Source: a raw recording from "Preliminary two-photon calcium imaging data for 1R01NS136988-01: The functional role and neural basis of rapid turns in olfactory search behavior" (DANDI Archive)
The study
GLNO neurons relay self-motion information through the paired noduli of the fly central complex to the EPG compass neurons, which track heading. The authors image left and right GLNO neurons in tethered flying Drosophila during mechanical or visual stimulation simulating rotation at different speeds, to ask how mechanosensation helps estimate self-rotation in rapid flight turns (saccades).

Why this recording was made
It is one of many sessions, here mechanosensory, not chosen for what it shows. Female sub-08, 3 days old, UAS-GCaMP7f;UAS-tdTomato x Gal4-R76E11. Two-photon imaging (930 nm) of the two noduli, one above the other; which is the fly's left is not stated. Left panel: GCaMP7f, brighter with calcium. Right panel: tdTomato, an activity-independent reference, same field. Channels were assigned from their dynamics because the file's labels appear swapped. The clip is an excerpt (raw frames 615-1556 of 2275, about 15.7 per s), 157 frames over 59.67 s, about 0.38 s each, 6 raw frames averaged, so faster changes are blurred. Background subtracted, smoothed, fixed contrast per panel; motion and bleaching not corrected. Stimulus times, wing movements and scale are not given; the picture may be rotated or mirrored.

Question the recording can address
Does GLNO calcium signal change over the session, in which nodulus, and do the two noduli change together, separately or not at all, relative to tdTomato?

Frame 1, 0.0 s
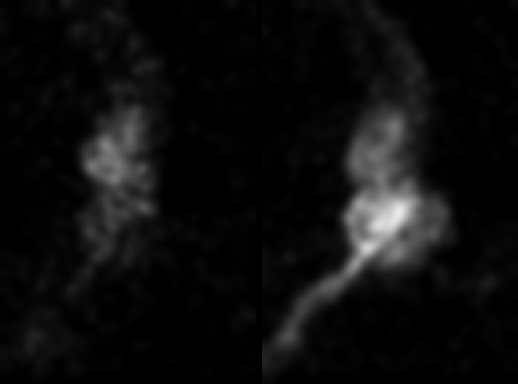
GLNO neurons carry self-rotation information from the lateral accessory lobe and gall to their terminals in the paired noduli (PMC6283239). They contact PEN neurons there (PMC9477501), whose calcium in the two noduli follows turning velocity in walking flies and which are thought to push the EPG heading bump around the compass (PMC5440168). A left-right difference in GLNO activity could therefore signal turn direction, and its size could signal speed. This session probes whether mechanical stimulation alone, mimicking rotation, drives these neurons. When they fire, calcium enters and binds GCaMP7f, which brightens, while tdTomato reports how much labelled membrane and cytoplasm is in focus.

The tdTomato outlines two compact terminal fields. The lower nodulus is the more strongly filled and is joined by a thick neurite bundle; a fainter tract curves past the upper one. GCaMP7f shows the opposite ranking: the upper nodulus glows while the lower is dim and its bundle barely visible. Per unit of tdTomato, the upper terminals carry about four times the calcium signal of the lower. That could be a real asymmetry in activity, but unequal indicator expression or bundle fluorescence adding to the lower tdTomato could also contribute. One frame gives no baseline, so I cannot yet say whether the upper side is strongly active or the lower side suppressed, nor whether a stimulus is on.

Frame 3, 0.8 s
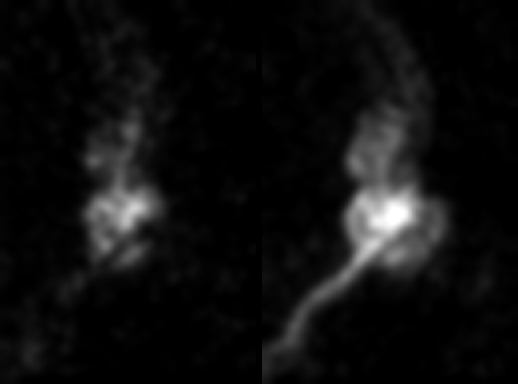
The two GLNO populations are exchanging activity: calcium rises sharply in the terminals of the lower nodulus while it falls in the upper one. The lower GCaMP7f signal is still weak at 0.4 s, then more than triples and becomes the brightest in the field within one averaged frame. The upper nodulus, already fading at 0.4 s, has lost over a third of its starting signal and is reduced to patches. tdTomato barely changes in the upper field and brightens slightly in the lower, which a little GCaMP7f bleed-through or a small focus shift could add, but neither explains opposite changes this large.

The exchange also means that unequal expression or bundle fluorescence cannot be the whole reason for the initial ranking; at least part of it was activity. The bundle stays dark where it crosses the glowing terminals, so the detectable calcium rise is concentrated in the terminals.

Opposite changes fit a signed rotation signal, with one side excited as the other loses drive or is inhibited. A mechanical stimulus or a self-generated turn could cause this.

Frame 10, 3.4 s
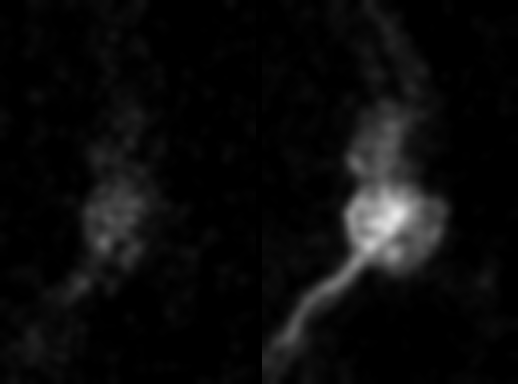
The calcium burst in the lower nodulus' GLNO terminals is brief: it peaks at about 1.1 s, stays high at 1.5 s, then drains over the next two seconds to a weak, patchy glow. tdTomato dims only slightly in the same terminals, so the fall is mostly lost calcium signal rather than lost focus. Excitation has probably ended or adapted, with pumps and exchangers clearing calcium. Slow unbinding from GCaMP7f may stretch the tail, so firing could have stopped well before the signal faded.

The upper terminals dim further as the lower ones peak, and do not rebound as they decline. The two sides therefore do not work as a strict see-saw: suppression or loss of drive in the upper population outlasts the lower burst, leaving both quiet. A transient rotation-related input followed by little drive to either side would fit, but without stimulus or wing records, a mechanical pulse and a self-generated turn remain indistinguishable.

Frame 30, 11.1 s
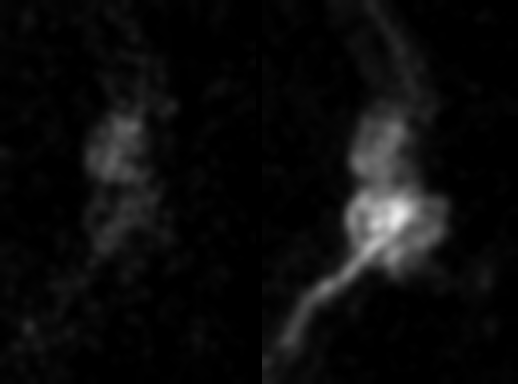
The upper GLNO population switches on in turn: its calcium jumps about threefold within one averaged frame at 5.0 s, just as the lower terminals drop. Until then the lower had levelled off as a weak glow through 4.6 s rather than draining fully. The upper terminals keep a clear lead to 6.1 s, near the level they held at the start of the recording, then fade. The two are weak and nearly matched from about 6.5 to 8 s, the lower edge ahead from 8.4 to 9.9 s, and the upper jump ahead again at 10.3 s and still lead at 11.1 s. tdTomato stays nearly steady, so these are changes in activity.

The lower swings are small beside the first burst, but the upper ones are not small for the upper field: relative to its weaker tdTomato, its signal at 5 to 6 s is close to what the lower reached in its burst. The see-saw I discounted is therefore largely restored, with a pause of a few seconds in which neither side was strong.

Opposing input to the two sides, or mutual inhibition through intermediate neurons, could produce this. Mechanical stimuli or steering movements in alternating directions are both possible drivers; the irregular spacing does not decide between them.

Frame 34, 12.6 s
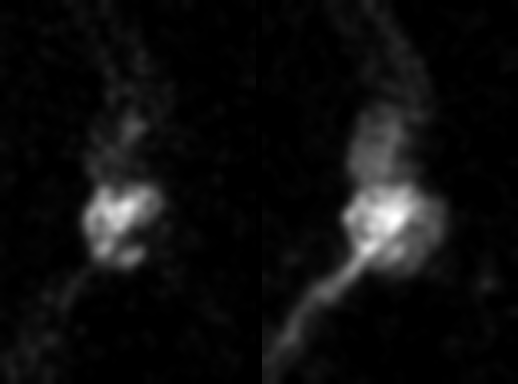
The lower GLNO population fires a second strong burst, again as the upper one falls silent, so the opposed response at 0.8 s was not a one-off. The upper terminals first strengthen at 11.9 s while the lower reach a low point. Lower calcium then jumps at 12.2 s and climbs further by 12.6 s, when the upper field keeps only faint patches. tdTomato changes far less, so slight motion cannot explain the exchange. The brief overlap at 12.2 s need not mean co-activation: frame averaging and GCaMP7f's slow decay could hide a simultaneous switch.

Calcium fills the main part of the lower field, but the dimmer flank seen with tdTomato stays dark. That flank may hold less responsive branches, or other labelled processes. The bundle is now faintly visible, suggesting a small calcium rise there too.

Onsets about 11 s apart could reflect repeated stimuli in one direction or two self-generated turns; two events cannot establish a schedule.

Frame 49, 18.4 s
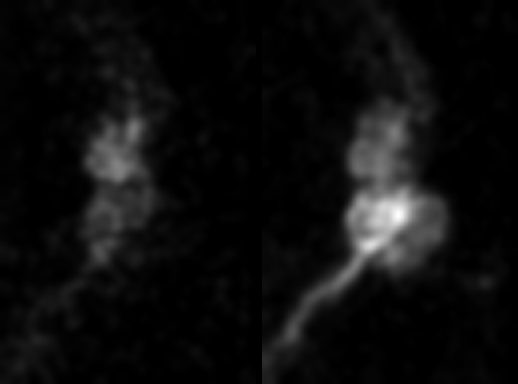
The lower GLNO population holds its calcium high for more than five seconds, then hands over abruptly to the upper one. What I called a second burst at 12.6 s is therefore a sustained state: the lower terminals dip to about half their peak near 14.2 and 16.1 s but recover each time and stay strong through 17.6 s, while the upper remain low. At 18.0 s the upper jump from near silence to match the lower, and by 18.4 s the lower have fallen to a dim glow. The upper field is not weakly active: allowing for its sparser tdTomato, its signal now rivals the lower field's own peaks. tdTomato in both fields stays nearly steady through the handover.

Because calcium is continually cleared, such a plateau needs ongoing input; one brief saccade would be unlikely to sustain it. A held mechanical stimulus, prolonged steering or a run of same-direction events fits better, and the dips favour drive that fluctuated. The sharp end suggests that drive stopped or reversed, and the simultaneous upper rise is consistent with release from inhibition or with opposite input.

The lower signal fell within about 0.8 s, so GCaMP7f unbinding alone probably does not explain the slower decline after the first burst; drive may have tapered then.

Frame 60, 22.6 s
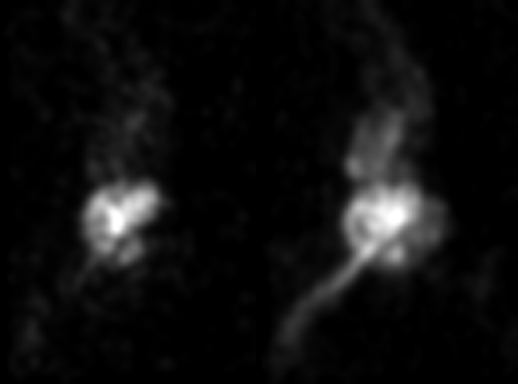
The lower GLNO population fires a third strong burst as the upper one falls silent, after about four seconds in which the upper side was the active one. The upper terminals dip at 19.9 s, recover by 20.3 s and reach their strongest signal yet at 21.4 s, while the lower stay at their dimmest level, almost background by 21.8 s. Set against each field's tdTomato, this upper episode is as strong as a lower burst; it looks fainter because the upper field holds less labelled material. Lower calcium starts to climb at 22.2 s and surges by 22.6 s, when the upper field nearly vanishes although its tdTomato remains. Losing drive or being actively inhibited would both explain that silence.

Along the lower nodulus' lower edge, tdTomato also brightens where GCaMP7f does, which bleed-through would produce. The bundle looks softer, so the tissue may also have shifted slightly, but neither explains the reversal. The dim flank again contributes little.

Lower-side onsets now fall roughly 10 to 11 s apart, which would suit repeated stimulation, but upper episodes came between them, and three events cannot exclude self-generated turns in alternating directions.

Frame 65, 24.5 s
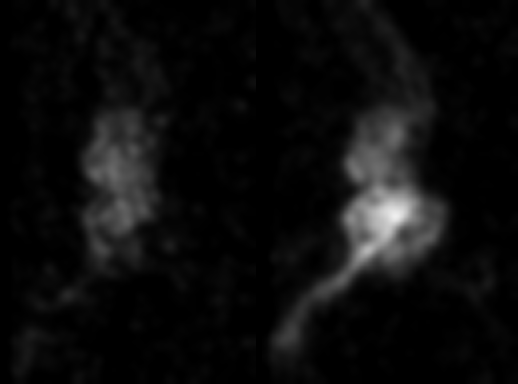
The lower GLNO population's third burst ends by handing over abruptly to the upper one, as the second did. Calcium in the lower terminals stays strong through 23.3 s and wanes gently to 24.1 s; by 24.5 s most of the signal is gone, while the upper terminals have doubled and are now slightly brighter than the lower. Relative to tdTomato, which shows both fields still in focus, the upper side already leads about twofold.

The gentle waning could be adaptation or weakening input. The sudden fall suggests that drive stopped or was actively inhibited, since continuing input would have slowed the loss. Upper recovery within the same averaged frame fits release from inhibition or a reversed rotation signal; the order is unresolved. The similar brightness is probably a passing crossover rather than true co-activity, since indicator still unbinding calcium would prolong the lower glow.

This burst lasted about 2 s, against more than 5 s for the second. Similar onset spacing with unequal durations could reflect stimuli of different speed or length, but self-generated turns would vary too.

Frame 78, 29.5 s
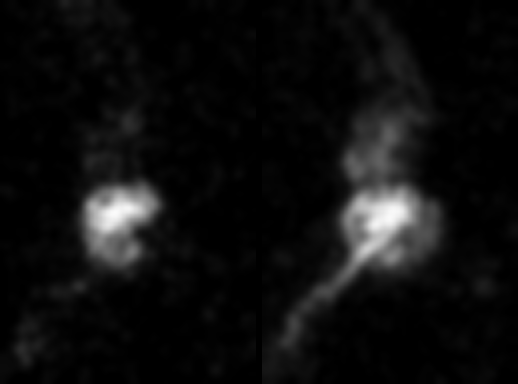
The lower GLNO population fires a fourth strong burst, but this time the upper one lets go first. After the 24.5 s handover the upper terminals lead until about 25.6 s, then lose half their calcium by 26.4 s and stay low. The lower terminals, already near their resting glow, change little over the same seconds, so for about three seconds neither side is strongly driven while tdTomato stays nearly steady. Strong activity on one side is therefore not always exchanged directly for strong activity on the other; the drive to both can be weak at once, as might happen when the fly is not turning or no stimulus is on.

The lower terminals then edge ahead from 27.5 s and surge by 29.5 s, leaving the upper field almost silent. That modest lead suggests a weak input before a larger one, or a small turn before a larger one. tdTomato changes shape slightly at 29.5 s because the labelled tissue shifts a little, too little to explain the surge.

This onset comes only about 7 s after the third and without a clear upper lead just before it, so the 10 to 11 s rhythm no longer holds. Irregular stimuli or self-generated turns both remain possible.

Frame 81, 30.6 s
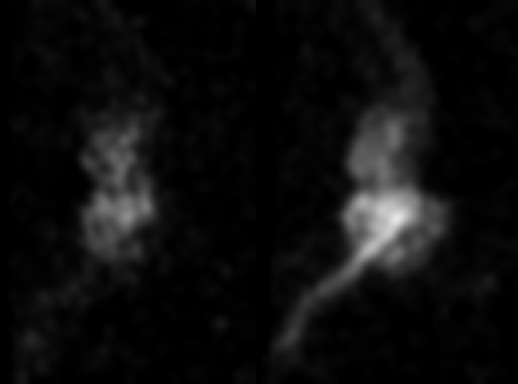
The lower GLNO population ends its fourth burst after only about a second, and the upper one regains calcium within the same averaged frame. Lower calcium stays strong through 29.8 s and shrinks slightly by 30.2 s, mainly in the part of the terminal field farthest from the upper nodulus, while the upper terminals remain nearly silent. At 30.6 s most of the lower signal is gone and the upper field is modestly active, with the lower still slightly ahead. tdTomato keeps both fields in view with only a slight shift, so this is a change in activity.

The lower fall could be simple loss of drive, but the upper rise requires new calcium entry. Tonic excitation released from inhibition, or a reversed rotation input, would supply it. The near-match may again be a crossover, partly created by averaging and residual calcium.

Three successive bursts have now ended this abruptly, despite lasting from about one to more than five seconds. The switch-off therefore probably follows a change in input rather than a fixed adaptation time, whether from the stimulus or the fly's own steering.

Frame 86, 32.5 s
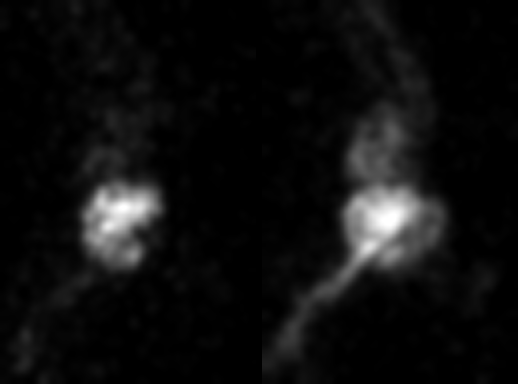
The lower GLNO population fires a fifth strong burst, only about 2.6 s after the fourth began, following a brief return of the upper lead. The near-match at 30.6 s was indeed a crossover: lower calcium keeps draining while the upper terminals lead at 31.0 and 31.4 s. The upper signal then weakens at 31.7 s, before the lower terminals surge at 32.1 s and climb further by 32.5 s, leaving the upper almost silent. tdTomato brightens in the lower field and dims somewhat in the upper, so a focus shift or GCaMP7f bleed-through may exaggerate the contrast, but not create a reversal this large.

Such quick re-firing at full strength shows no lasting fatigue or depletion in the lower neurons, supporting a change in input as the reason the last burst ended. If the upper dip at 31.7 s is real, its drive weakened before the lower surge, arguing against silencing by lower output alone. The short interval suggests clustered stimuli or successive self-generated turns.

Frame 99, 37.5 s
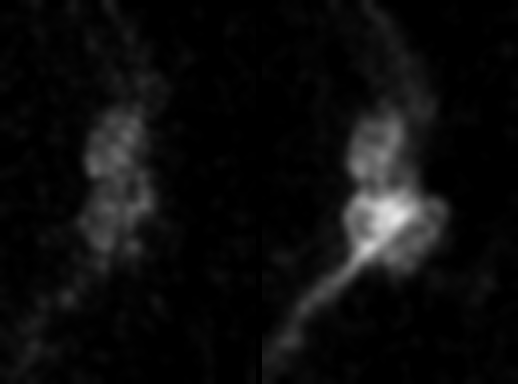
The lower GLNO population turns its fifth burst into a second sustained state, lasting about 5 s, then hands over abruptly to the upper one. Lower calcium wavers rather than decaying steadily: it eases at 33.3 to 33.7 s, is strongest near 34.4 s, drops partway at 36.0 s and is back near its peak at 36.7 s. By 37.5 s most of it is gone and the upper terminals lead, slightly in brightness but clearly when each field is judged against its own tdTomato.

The rebound just before the collapse argues further against progressive adaptation; renewed drive was probably withdrawn or reversed. The upper field shows slightly more signal during both partial dips, which could mean graded opposition, as expected if turn speed scales the imbalance, but these traces are too near background to rely on. Its real recovery comes in two frames at the end of the burst. At the handover tdTomato dims slightly in the lower field and brightens in the upper, as GCaMP7f bleed-through would make it do, but the lower GCaMP7f loss is far larger. A fluctuating stimulus or a run of same-direction turns would both fit.

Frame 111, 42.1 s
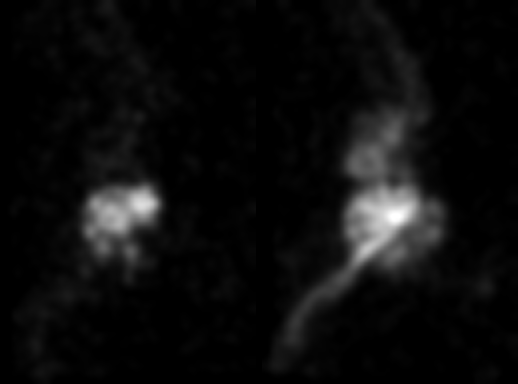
The lower GLNO population fires a sixth strong burst after the upper one has slowly let go and left both quiet. After the handover the upper terminals climb to one of their strongest levels at 37.9 to 38.3 s, then lose calcium steadily over about three seconds and are nearly silent by 41.3 s. The lower stay close to their resting glow throughout, slipping only a little further, and tdTomato still shows both fields.

The upper population thus falls to the level it has during bursts while the lower is still weak, so strong lower output cannot be what quiets it here. Its own input probably waned. A slow decline like this differs from the abrupt exchanges at burst onsets, and would fit a decelerating turn, a fading stimulus or a rebound that runs down; whether any drive shared by the two sides also dropped cannot be judged when the lower is already near its floor.

By 42.1 s lower calcium has surged while the upper remains almost silent. Calcium is highest at the terminal field's edge near where the bundle ends, perhaps marking branches that rise first. tdTomato also changes shape there, so slight motion may affect that pattern, but not explain the surge.

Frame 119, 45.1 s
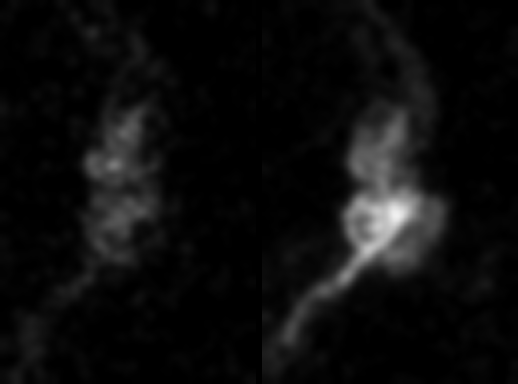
The lower GLNO population's sixth burst wanes before it ends, and the upper one takes over only as the lower signal collapses. Lower calcium is highest at 42.5 to 42.8 s, eases through 44.4 s, is roughly halved at 44.8 s and is weak by 45.1 s. That last fall takes about 0.8 s, much as at earlier handovers, so the gradual part is the earlier waning, when drive probably weakened or adapted, as in a decelerating turn or fading stimulus. The upper terminals stay nearly silent through 44.4 s, show only faint patches at 44.8 s, then brighten more than twofold within one averaged frame to lead at 45.1 s. tdTomato keeps both fields in view throughout. The upper side thus returns abruptly, not in proportion to the lower side's waning.

The bright edge patch at 42.1 s did not stay dominant: the centre brightened within a frame, so those branches may simply have risen earlier. The bundle becomes faintly visible from 43.2 s and remains so as the terminals dim. Slower calcium changes there are possible, but its tdTomato also sharpens, so a focus shift could contribute.

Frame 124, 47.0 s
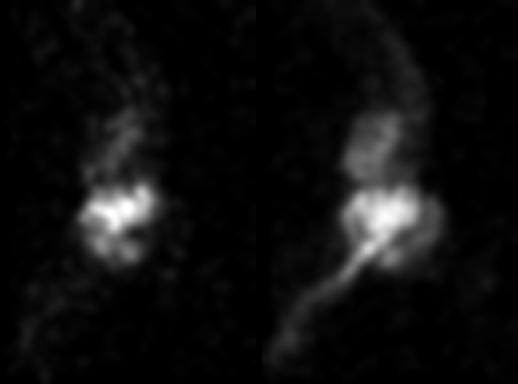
The lower GLNO population fires a seventh strong burst, this time straight out of a stable upper lead. After the 45.1 s crossover the upper terminals hold calcium near the top of their usual range through 46.7 s while the lower stay weak. Within one averaged frame the lower then surge and the upper drop to a dim streak. tdTomato brightens slightly in the lower field but keeps the upper in view, so slight motion or bleed-through cannot explain the exchange.

Neither a quiet period on both sides nor a clear upper dip came first, so those preludes to earlier bursts are not required. A sudden stimulus or turn, or a reversal of direction, would fit better than a slowly building input. The upper remnant may be calcium not yet cleared, or a switch partway through averaging.

The lower field is brightest toward the upper nodulus and weaker on the far side, but that side is also dimmer at rest and has sparser tdTomato, so most of the difference probably reflects how much labelled terminal lies there rather than weaker drive.

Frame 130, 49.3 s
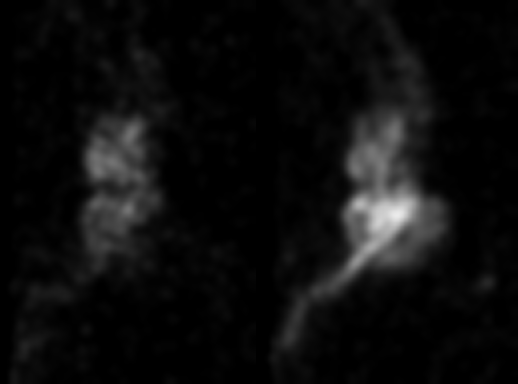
The lower GLNO population's seventh burst lasts about two seconds, peaks late, then ends over about a second before the upper one takes the lead. Lower calcium stays strong and is highest at 48.2 s, so drive was maintained or growing after the sudden onset. It then falls through 48.6 and 49.0 s to a weak glow at 49.3 s, only a little more slowly than at earlier handovers, so GCaMP7f's slow decay could account for much of the taper. The upper streak left at 47.0 s is nearly gone by 47.4 s, consistent with uncleared calcium or a switch during averaging. The upper terminals are barely stronger at 49.0 s and more than double by 49.3 s, when they lead in brightness and by nearly threefold relative to tdTomato. Their return is again abrupt and late.

The lower bundle becomes faintly visible from 47.8 s and stays so through 49.0 s as the terminals dim, while its tdTomato barely changes. That weakens the focus-shift explanation I offered at 45.1 s: calcium probably does rise in the neurites, later than in the terminals, and may clear more slowly there.

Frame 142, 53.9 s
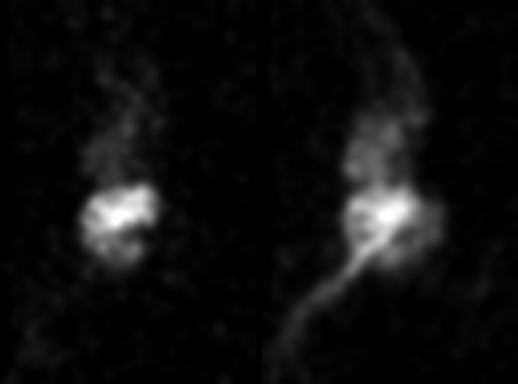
The lower GLNO population fires an eighth strong burst, after more than four seconds in which the upper one was mostly ahead. The upper terminals reach one of their strongest levels at 49.7 to 50.1 s, then decline to about 51.3 s while the lower rest near their floor. Both are weak around 52.0 to 52.8 s, when the lower edge ahead, and the upper then jump back to a clear lead at 53.2 and 53.6 s. A slight lower lead therefore need not grow into a burst, unlike at 28.7 s.

By 53.9 s lower calcium has surged, about fourfold in one averaged frame, and the upper terminals have dimmed without going fully silent. tdTomato shifts slightly in the lower field, too little to explain this. The remnant may be uncleared calcium, as at 47.0 s. A direct exchange from an active upper side fits a reversal of rotation input better than a start from rest.

Calcium is again brightest in the branches nearer the upper nodulus, where tdTomato is denser too. The bundle is dark at this onset, consistent with neurite calcium rising later than in the terminals. The roughly 7 s interval keeps the onsets irregular.

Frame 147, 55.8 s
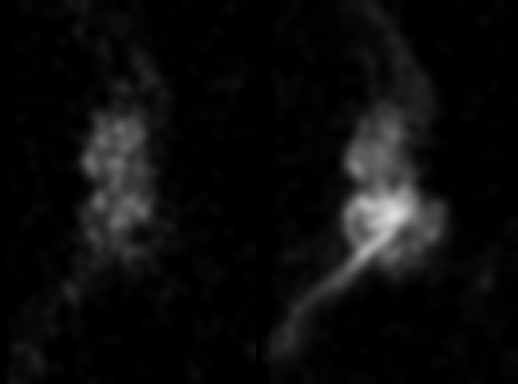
The lower GLNO population's eighth burst holds for over a second, then collapses in under a second as the upper one regains the lead. Lower calcium stays strong through 54.7 s, eases slightly at 55.1 s, falls well below that at 55.5 s and is weak by 55.8 s, a decline much like earlier handovers and consistent with drive stopping while the indicator unbinds. tdTomato in the two fields changes only slightly, so this is a change in activity. The upper terminals show faint patches at 55.5 s, then nearly double in the last frame; they are now somewhat brighter than the lower and well ahead relative to tdTomato. Their rise needs new calcium entry, so input probably reversed or inhibition lifted.

The upper remnant at 53.9 s has almost gone by 54.3 s, as uncleared calcium or a switch during averaging would predict.

The lower bundle, dark at onset, becomes visible late in the burst, clearest around 55.1 s, and lingers faintly as the terminals empty. This third such lag supports slower calcium changes in the neurites, although its tdTomato also sharpens somewhat.

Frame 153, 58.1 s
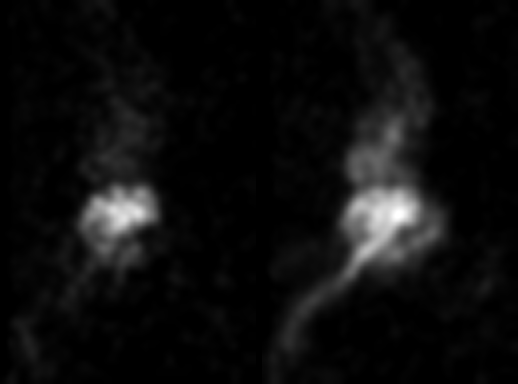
The lower GLNO population fires a ninth strong burst after the upper one has run down on its own, as it did before the fourth and sixth. The upper terminals lead strongly at 56.2 and 56.6 s, as the lower finish draining, and more weakly through 57.4 s; by 57.8 s both share a weak, even glow while tdTomato stays nearly steady. The lower have been near their resting level since 56.2 s, so strong lower output did not cause the upper loss; the upper side's own drive probably waned. The movie does not show whether the two share that drive.

By 58.1 s lower calcium has surged and the upper is dimmer still. The tdTomato bundle bends differently and the upper field changes shape, as labelled structures have at several earlier onsets. Bleed-through could brighten tdTomato but would not move a neurite. Measured on the bundle and tract, which are little affected by terminal calcium, the tissue does step slightly, by about two hundredths of a nodulus' width, in a consistent direction when lower bursts begin. An applied mechanical push or a vigorous self-generated turn could do this.

The lower bundle is already faintly visible at this onset, so the neurite lag seen in earlier bursts is a tendency rather than a rule.

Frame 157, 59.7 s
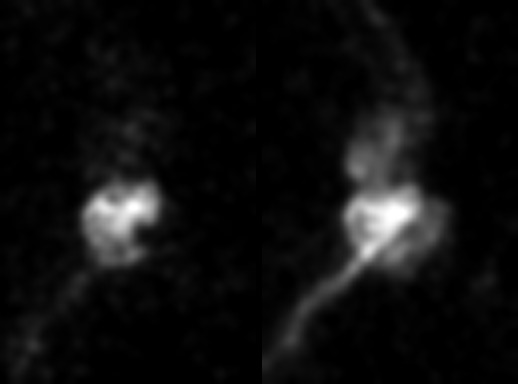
The lower GLNO population keeps its ninth burst going to the end of the recording, its calcium peaking at 58.5 to 58.9 s and easing only modestly by 59.7 s. Drive must therefore be persisting, perhaps weakening or partly adapting. The upper terminals fall close to background by 58.5 s and show no clear recovery, consistent with opposition lasting as long as the lower side is strongly driven. How this burst ends is unseen.

The tdTomato bundle keeps jittering during the burst. Over the whole excerpt, though, the tissue sits slightly displaced during lower bursts compared with the periods between them, and tends to step back when they end. Random sway would not line up with activity in this way, so the bursts probably accompany a physical event, either a stimulus push or the fly's own steering; which one the movie cannot say. The bundle's calcium signal strengthens again by 59.3 s, about a second into the burst, in keeping with its usual lag.

Across this excerpt the two noduli take turns. The upper looks fainter, but relative to its tdTomato it reaches the same strength as the lower, chiefly between the lower bursts. Signed rotation input to both sides would probably explain this, with periods of weak drive when neither is active.

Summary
GLNO neurons carry self-rotation signals to the paired noduli. They contact PEN neurons there (PMC9477501), whose nodulus calcium follows turning velocity in walking flies and which are thought to move the EPG heading signal (PMC5440168). GCaMP7f reports calcium in the GLNO terminals, and tdTomato shows that those terminals remain in view.

The two populations alternate. The lower one fired nine bursts, appearing at about 0.8, 12.2, 22.6, 29.5, 32.1, 42.1, 47.0, 53.9 and 58.1 s. Most lasted one to three seconds, but the second and fifth held for about five, which implies continuing input. During each the upper terminals dimmed, often almost to background. Between bursts the upper population had its own active episodes, usually rising within one or two averaged frames as lower calcium collapsed (5.0, 18.0, 24.5, 30.6, 37.5, 45.1, 49.3 and 55.8 s). Only after the first burst was there a gap of about two seconds before it returned. Sometimes the upper side then faded while the lower was still near rest, leaving both weak (26.4 to 29.1 s, 39.8 to 41.7 s, 57.8 s). The last burst was still running at 59.7 s. Signed rotation input to the two sides would probably explain this, but its source is unknown.

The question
This excerpt partly answers the question. GLNO calcium signal changes strongly in both noduli. The lower is the brighter in GCaMP7f, but it also holds about twice the tdTomato signal. Relative to tdTomato, both rest at about the same level, reach about the same peak and vary about five- to sixfold. The two usually change in opposite directions (rank correlation about -0.7): each was in the upper part of its range for a little over a third of the frames, neither for about 28%, and both together almost never. They are therefore strongly opposed, without one always replacing the other. tdTomato rises and falls slightly with GCaMP7f in each nodulus by a similar fraction, which is best explained by bleed-through rather than focus. The movie cannot show whether mechanical stimuli caused the switches, which turn direction each side encodes, or what happened in the rest of the session. In four other sessions of the dataset, two mechanosensory and two with visual motion, the noduli also alternate, so alternation by itself does not identify a mechanical drive.

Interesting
The exchange is abrupt and nearly symmetric. Upper terminals return in one or two averaged frames, while lower signal takes about 0.8 s to drain, a time similar from burst to burst after the first and perhaps set largely by the indicator and calcium clearance. Reciprocal inhibition or reversal of a common rotation signal would both produce this. I am confident in the pattern and unsure of its cause. Faster imaging with wing movements and stimulus times, then silencing one GLNO population, would separate them.

The tissue shifts slightly and in a consistent direction when lower bursts begin, and tends to shift back when they end. The shift is seen in the bundle and tract, which carry little of the calcium change, so bleed-through does not explain it. It is far too small to create the bursts, but it suggests that they accompany a mechanical push or a self-generated turn. Relating brain displacement to logged stimuli and wingbeats would tell which.

Calcium in the lower bundle tends to rise about 0.4 s or more after the terminals and to linger, which its tdTomato does not mirror, while a tdTomato-labelled flank of the lower nodulus never lights up. The neurites may integrate or clear calcium more slowly, and the flank may belong to other labelled processes. Brighter calcium in the branches nearer the upper nodulus mostly follows label, since near and far parts rise by similar factors. Volumetric imaging with sparse labelling would test these readings.

